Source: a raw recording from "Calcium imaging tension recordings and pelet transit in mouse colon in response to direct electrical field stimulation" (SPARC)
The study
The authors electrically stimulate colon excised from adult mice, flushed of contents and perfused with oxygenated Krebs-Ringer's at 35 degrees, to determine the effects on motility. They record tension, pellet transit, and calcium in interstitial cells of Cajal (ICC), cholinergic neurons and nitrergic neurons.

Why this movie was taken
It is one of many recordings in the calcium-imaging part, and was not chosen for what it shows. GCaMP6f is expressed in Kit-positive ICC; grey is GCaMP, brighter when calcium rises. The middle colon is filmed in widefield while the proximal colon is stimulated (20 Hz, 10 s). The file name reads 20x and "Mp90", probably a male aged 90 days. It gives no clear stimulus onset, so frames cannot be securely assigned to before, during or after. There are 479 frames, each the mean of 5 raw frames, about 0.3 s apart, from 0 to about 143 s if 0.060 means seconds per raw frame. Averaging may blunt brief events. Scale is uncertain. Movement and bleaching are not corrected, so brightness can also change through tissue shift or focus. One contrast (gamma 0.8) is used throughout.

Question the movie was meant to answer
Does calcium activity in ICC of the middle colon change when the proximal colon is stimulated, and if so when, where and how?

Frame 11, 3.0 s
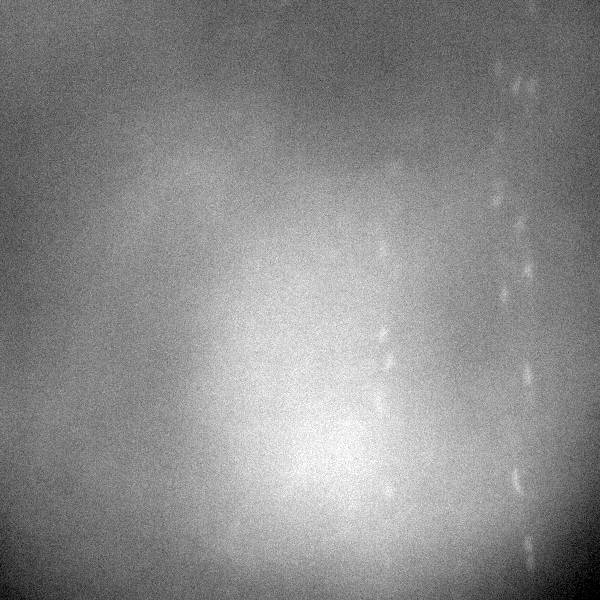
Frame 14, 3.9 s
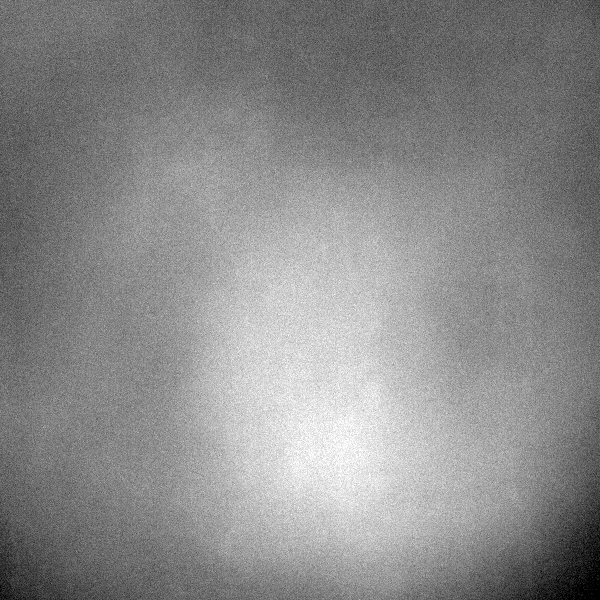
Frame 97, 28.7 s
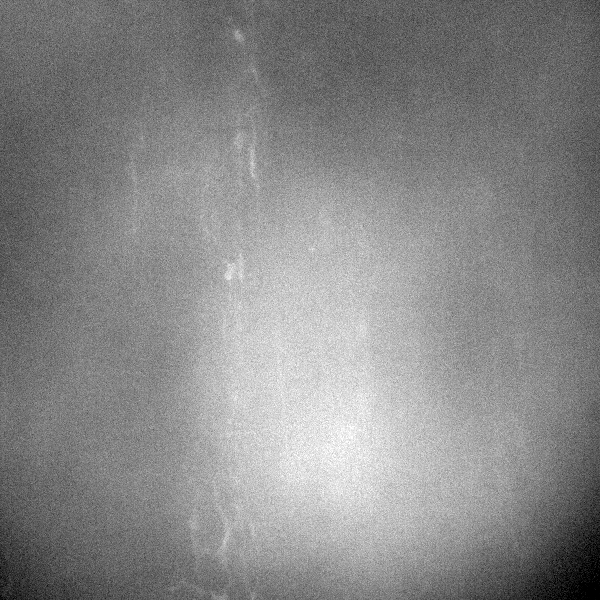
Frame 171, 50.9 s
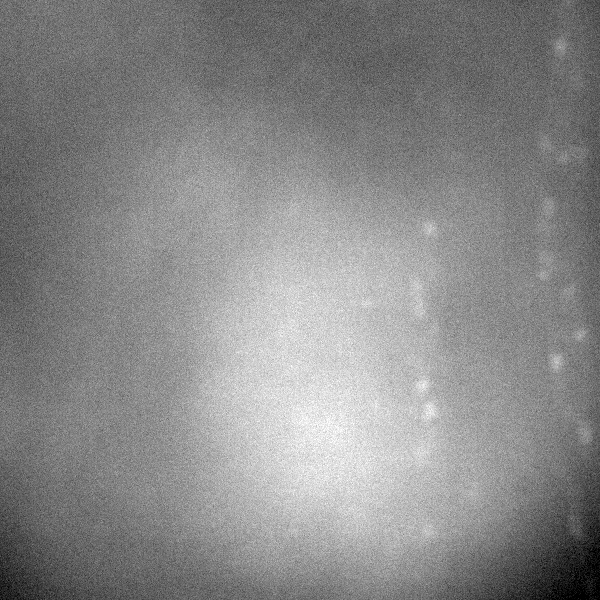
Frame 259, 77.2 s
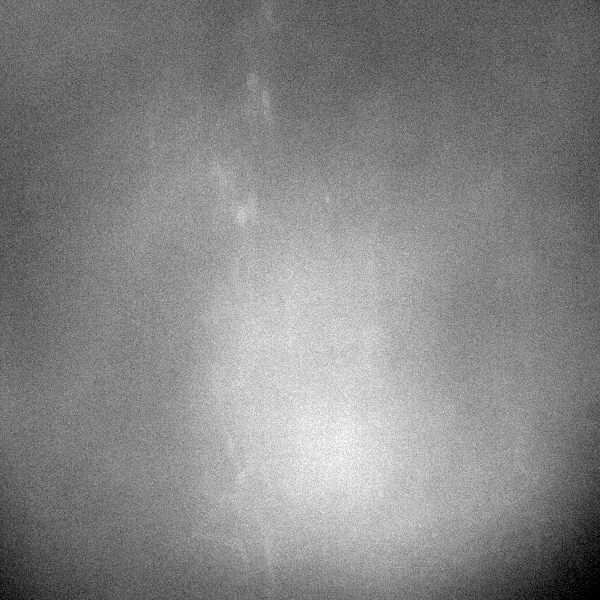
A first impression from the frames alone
Sliding along the fibres almost stops while the rhythmic passage through focus continues. Seen: the earlier notes measured sliding falling to about a fifth or less from about 37 to 49 s, while strips still crossed focus about every 4.2 s. In the sheets, the paired first-strip bodies lie at nearly the same level at 40.7 and 44.9 s, but shift clearly between other cycles. Known: nitrergic nerves inhibit colonic muscle, and stimulated neurons in companion recordings are active over the same frames. Inference: a neural input may silence one muscle layer or contraction mode and spare the pacemaker-like movement. If the strips run with the circular muscle, the lost component is circumferential and the spared one may be longitudinal or a slow-wave ripple. Layer and orientation are unknown. A residual focus rhythm driven passively by the perfusion pump would also survive inhibition.

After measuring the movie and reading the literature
Pacemaker calcium waves continue while gut wall stills
In one of three recordings, the rhythmic twitching of the mid-colon wall almost stopped at about the time the upper colon should have been stimulated, while three successive flashes, most likely calcium waves, still crossed its pacemaker-type cells on time; whether nerves caused this was not tested.

The tests that would settle the cause are missing: no nerve blocker, sham, tension or stimulus log is available. The one replication that could be tried came out negative: 0 of 2 other Kit movies show the arrest. What follows rests on one movie.

In that movie, strips of ICC light up about every 13-14 frames and the tissue slides several pixels per frame as they do. In roughly frames 121-165 the sliding almost stops, to 0.57 px/frame from 4.0-7.8 in the middle strip and 0.75 from 3.7-5.8 in the far strip. The three flashes of this window are the three stillest of 36 and of 37 in those strips. The first strip is weaker, and one of its stillest flashes precedes the window. Movement across the strips falls too, so the loss is not confined to the fibre direction, and no muscle layer is singled out.

The flashes persist. The first reader took them for strips passing through focus. Calcium is more likely: the clearest soma keeps its across-strip width while its brightness changes more than twofold, and fixed pixels rise fast and decay. A bright speck does not closely follow the flashes. This is not proof. The soma's along-strip width changes, the speck's depth is unknown, and a measured difference between processes and somata was circular and is withdrawn. Flash interval and brightness stay within the movie's range. Averaging and contrast scaling are constant throughout and could not create the arrest.

The timing fits stimulation. The probable source paper, PMC11937701, gives 20 frames per second and 10 s of stimulation starting at 30 s, which is frames 121-161 here. Neurons in companion movies are active over much the same frames. An nNOS movie shows a clear arrest, one ChAT movie a partial one, and another ChAT movie cannot tell.

In the other two Kit movies motion was small beforehand, did not fall, and a large movement began near frame 150, inside the expected stimulus. Their ICC flashes continued to about frame 160. Continuing flashes are thus seen in 3 of 3 Kit movies, but with a stilled wall in only 1.

The favoured but untested mechanism is descending inhibition that suppresses contraction while these ICC keep pacing. Mechanical holding by the proximal gut remains possible. The paper infers relaxation for the length of the stimulus but, in the passages read, gives no ICC calcium then. Neural suppression of ICC calcium is published for other ICC classes. What is left as new is a single instance of continuing ICC waves in a stilled wall; Bayguinov 2010 could not be read.

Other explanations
1. Passive focus rhythm (pump or ripple) with sliding stopped: about 13%. For: widefield, unknown speck depth, changing along-strip soma width, speck r = 0.28 with the middle strip. Against: stable across-strip width in the best soma, fixed-pixel rise and decay, speck r = 0.05-0.15 with the other strips. Contrast rhythm falls in the nNOS movie (0.06 versus 0.11-0.30) but not in ChAT 21_0126 (0.042 versus 0.027-0.087), so that test is split.

2. Tonic shortening or stretch from the stimulated proximal gut holds the wall still without local inhibition: about 20%. For: drift continues, no tension record. Not excluded.

3. Selective silencing of one muscle layer: about 5%. Against: dx and dy both fall.

4. Chance quiet spell: about 5%. For: 0 of 2 other Kit movies repeat it, and first-strip flash 98 was still before the window. Against: exactly the three stillest flashes in two strips, at the documented time, and a clear arrest in the nNOS movie.

5. Direct current spread: under 5%.
These are judgements and overlap.

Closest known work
Nearest: PMC11937701 (opened). Same preparation and stimulus; infers relaxation during stimulation and shows ICC-movement coupling at rest. Left as new: ICC waves continuing through a wall arrest at the time of EFS, in one movie.

PMC5900014 (opened by passages): EFS nearly abolishes calcium transients in small-intestinal ICC-DMP in the first 2 s (1.05 to 0.125 per s), blocked by L-NNA plus MRS 2500 and described as similar with L-NNA alone. Opposite response, different ICC class, organ and stochastic signal.

PMC6416298 (opened by passages): TTX, L-NNA and ODQ raise calcium firing in proximal-colon ICC-IM. Different class; no evoked arrest in the passages read.

PMC7806270 (opened by passages): colonic ICC-SM make rhythmic calcium clusters at ~15 per min, frequency little changed by pinacidil (15.1 to 16.5). No nerve stimulation in the passages read.

PMC7817771 (abstract only): small-intestinal myogenic contractions persist without nerves.

Bayguinov 2010 (colonic ICC-MY calcium during reflexes and motor complexes; seen only as a reference) is the main unread risk.

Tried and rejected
- Flashes as focus passages: tested by soma width, fixed-pixel traces and speck; judged less likely, not excluded.
- Process-before-soma decay measured on selected pixels: withdrawn as circular; only the visual impression in a check is kept.
- Layer-specific loss of along-fibre motion: rejected, both axes fall.
- Speck as a whole-movie tracker: rejected, lock outside the window is doubtful.
- Contrast rhythm in neuron movies as a test for residual focus motion: split, 1 for and 1 uninformative or against.
- Raised between-wave brightness in the middle strip during stillness: not claimed.
- Arrest in the other Kit movies: looked for, not found, 0 of 2.
- A check gave no output; repeated at half resolution.

